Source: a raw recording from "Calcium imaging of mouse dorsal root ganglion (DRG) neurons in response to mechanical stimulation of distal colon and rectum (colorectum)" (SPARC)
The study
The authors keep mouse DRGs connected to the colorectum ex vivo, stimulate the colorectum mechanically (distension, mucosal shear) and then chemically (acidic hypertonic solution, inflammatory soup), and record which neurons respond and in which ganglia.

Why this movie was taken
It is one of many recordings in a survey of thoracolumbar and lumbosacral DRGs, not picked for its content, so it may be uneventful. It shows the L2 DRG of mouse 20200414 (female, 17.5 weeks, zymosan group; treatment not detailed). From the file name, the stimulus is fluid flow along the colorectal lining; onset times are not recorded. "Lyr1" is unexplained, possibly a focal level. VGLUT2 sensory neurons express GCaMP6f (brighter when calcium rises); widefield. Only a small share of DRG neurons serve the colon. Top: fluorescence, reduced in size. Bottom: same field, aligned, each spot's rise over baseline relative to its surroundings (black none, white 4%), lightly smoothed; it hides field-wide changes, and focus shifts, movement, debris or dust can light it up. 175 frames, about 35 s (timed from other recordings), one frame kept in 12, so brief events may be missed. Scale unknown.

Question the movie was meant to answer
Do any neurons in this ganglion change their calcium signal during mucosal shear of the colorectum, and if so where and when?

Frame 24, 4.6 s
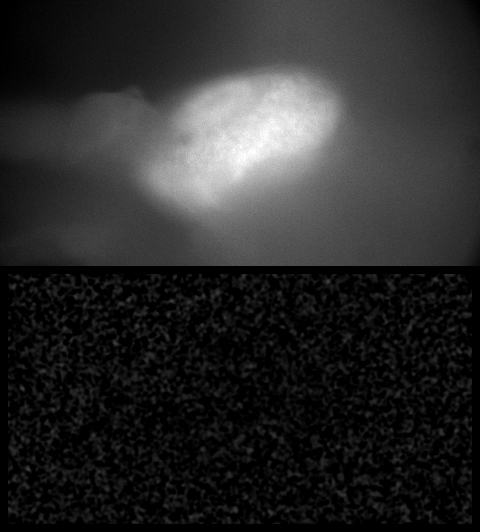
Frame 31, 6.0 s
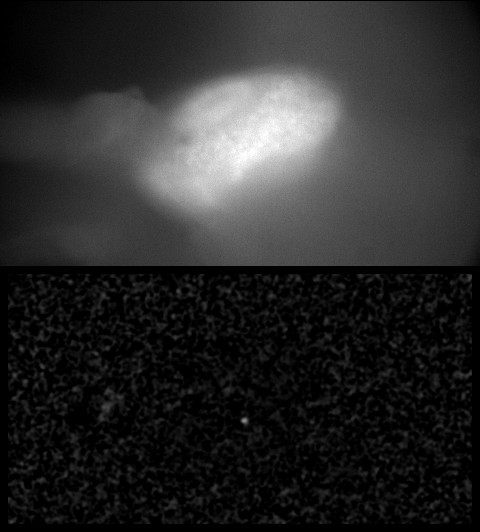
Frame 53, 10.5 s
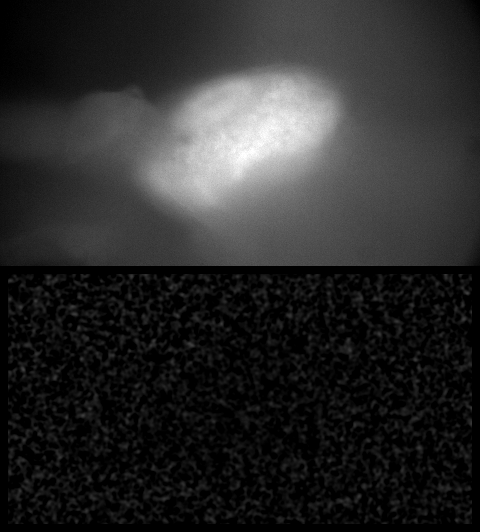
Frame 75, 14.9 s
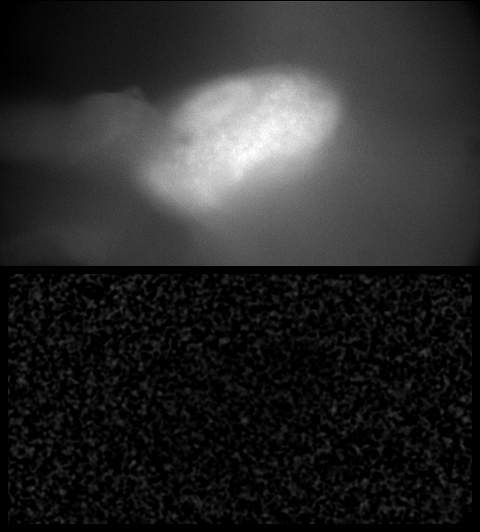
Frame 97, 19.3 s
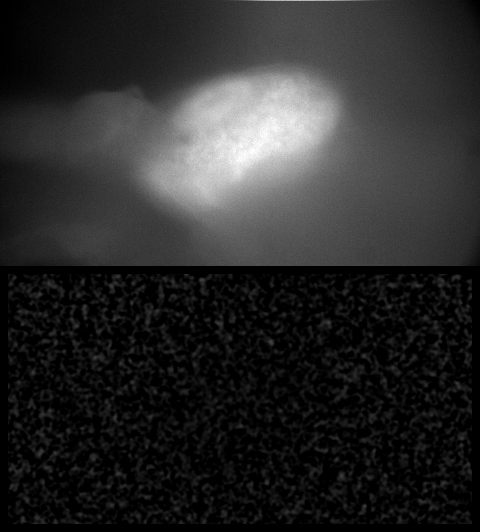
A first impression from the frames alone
One neuron discharges intermittently throughout the recording while almost all its labelled neighbours stay quiet. Frames: a compact spot recurs at exactly the same place (for example 0.8, 5.8-6.8, 8.9, 16.9, 19.9, 24.9, 27.0 and 30.0 s). It returns to the grain between bouts (2.8-4.8, 10.5, 13.9, 23.7 and 28.2 s). Established: spikes invading a DRG soma open voltage-gated calcium channels and raise GCaMP6f signal, and most DRG somata are silent without stimulation. Inference: this is an ongoing irregular discharger rather than a time-locked shear responder. It is already active within a second of the start, and the earlier summary reports a spot at the same place in this ganglion's other recordings. In a zymosan-group animal it could be a spontaneously active, possibly sensitised afferent, or a cell whose axon was injured in dissection and has nothing to do with the colon.

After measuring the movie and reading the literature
One nerve cell fires before the gut moves
In a mouse sensory ganglion kept alive outside the body, one nerve cell flickers on and off irregularly in all four recordings of that ganglion, each time already before tissue movement suggests the gut is being stimulated; why it fires is unknown.

One cell body in this L2 ganglion is intermittently active throughout the recording; the first reader's description holds. What cannot be tested comes first: there is no rest recording, stimulus log, nerve block, full-rate trace or saline comparison, so cause and relation to the colon stay open.

The spot at (244,154) is the most variable point in the movie, with 17 bouts covering 35% of frames; 0 of 1500 other ganglion positions match it. Its core is clipped at 255 in the top panel, but the flank reproduces the time course (r 0.84).

It is tissue rather than dirt. During distension the ganglion slides nearly 3 pixels and the active spot moves about 2 pixels with it. It is compact in Lyr1 and broader in Lyr2, as focus would do (inference).

Could processing create it? The bottom panel is baseline-subtracted and smoothed, so I tested early activity in raw frames against quiet frames at the same tissue position. The spot stands out in 4 of 4 L2 movies (z 4.5-14.7). Keeping one frame in 12 can hide events but would not produce multi-frame rises.

Ongoing or evoked? Tissue motion serves as stimulus proxy: in the Lyr1 distension movie four plateaus match the published 5-s steps; in Lyr2 distension the steps are unclear. The cell is active in the still window before stimulation in 4 of 4 movies, though in the main movie this is a single bout. Bottom-panel activity does not differ between on and off (p 0.20-0.84). Against this, the main movie's flank trace is 0.3% higher during inferred flow (p 0.02, uncorrected, 1 of 4 movies), and Lyr2 shear does not repeat it (p 0.96). Modest flow modulation therefore remains possible. Activity is highest early in 3 of 4 movies, which leaves carry-over or a recording-onset effect open.

"Almost all neighbours stay quiet" is fair here: two other compact spots pass. But two further L2 cells flicker in the Lyr2 movies, and both other ganglia opened contain intermittently active cells, so the behaviour is not peculiar to this cell.

Ongoing DRG calcium transients are known, including in about 10% of neurons in control mice in vivo (PMC11017743). The source paper reports evoked responses and mentions neither spontaneous activity nor zymosan.

A practical point (inference): the published detector picks neurons by variance, so such a cell could be mistaken for a muscular-mucosal afferent unless pre-stimulus firing is checked.

Verdict: observation confirmed; ongoing discharge likely (about 70%) for this one cell; zymosan or injury untested; an ordinary case of a known phenomenon.

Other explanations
(1) Fixed speck, focus or registration flicker: about 3%; moves with tissue, present in position-matched frames. (2) Purely shear- or distension-driven: about 8%; active before inferred stimulation in 4 of 4 movies, after it in 1 of 2 shear movies (flank trace silent after flow in Lyr2 shear). Ongoing firing with added flow modulation is not excluded (p 0.02 in main). (3) Carry-over from earlier stimulation, or an effect of recording/light onset: about 20%; activity is highest early in 3 of 4 movies (5-s means 249 to 36, 97 to 3, 90 to 24; main 34 to 34), and (249,158) in T12 falls 111 to 2, while other cells do not. Cannot be tested without rest records. (4) Axon injured or stretched in dissection (dura stripped, nerves dissected) versus sensitised or naturally ongoing afferent: not separable. (5) Calcium oscillation without spikes: about 5-10%, untested.

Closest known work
Nearest opened: PMC11017743 (passages read): in vivo GCaMP6s imaging of L4 DRG; spontaneously active neurons silenced by lidocaine on the nerve; 31.5% after CFA vs 10.2% in controls. Same: somatic calcium transients without applied stimulus, also in controls. Differs: in vivo, skin/joint inflammation, with nerve block. Left as new: only one such cell seen in an ex vivo colorectum-attached L2 ganglion. PMC7991386 (opened): the method; evoked single-spike transients above 3.5% lasting 1.31 s. Peaks here are smaller (up to about 2.9%) and narrower (0.56 s at half height vs the paper's width at 25% of peak), possibly from background dilution, clipping of the baseline at zero and sampling, so spike counts cannot be read off. PMC6513768 (opened, word search only, no match): same laboratory's earlier survey. PMC6529466 (abstract only): rapid spontaneous activity in adjacent uninjured DRG after nerve transection; a lead. PMC12140901 (abstract only): spontaneous/clustered firing after nerve injury; a lead.

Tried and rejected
Dust/hot pixel. Motion/focus (position-matched test). A baseline-subtraction artefact of the bottom panel behind the early activity: rejected, because the raw fluorescence shows it. Locking to tissue jerks: lagged correlation 0.03 or below in main, negative in the other three. Rhythmicity: weak 0.37 Hz peak (13.5% of power), interval CV 0.51; no rhythm claimed. Lyr1 and Lyr2 shear as one simultaneous recording: best cross-correlation 0.26, treated as separate runs. Nerve-root patch near (111,131): diffuse, not compact. Fixed arcs near (229,124) and (236,123) recur in other ganglia, hence optics; not counted.

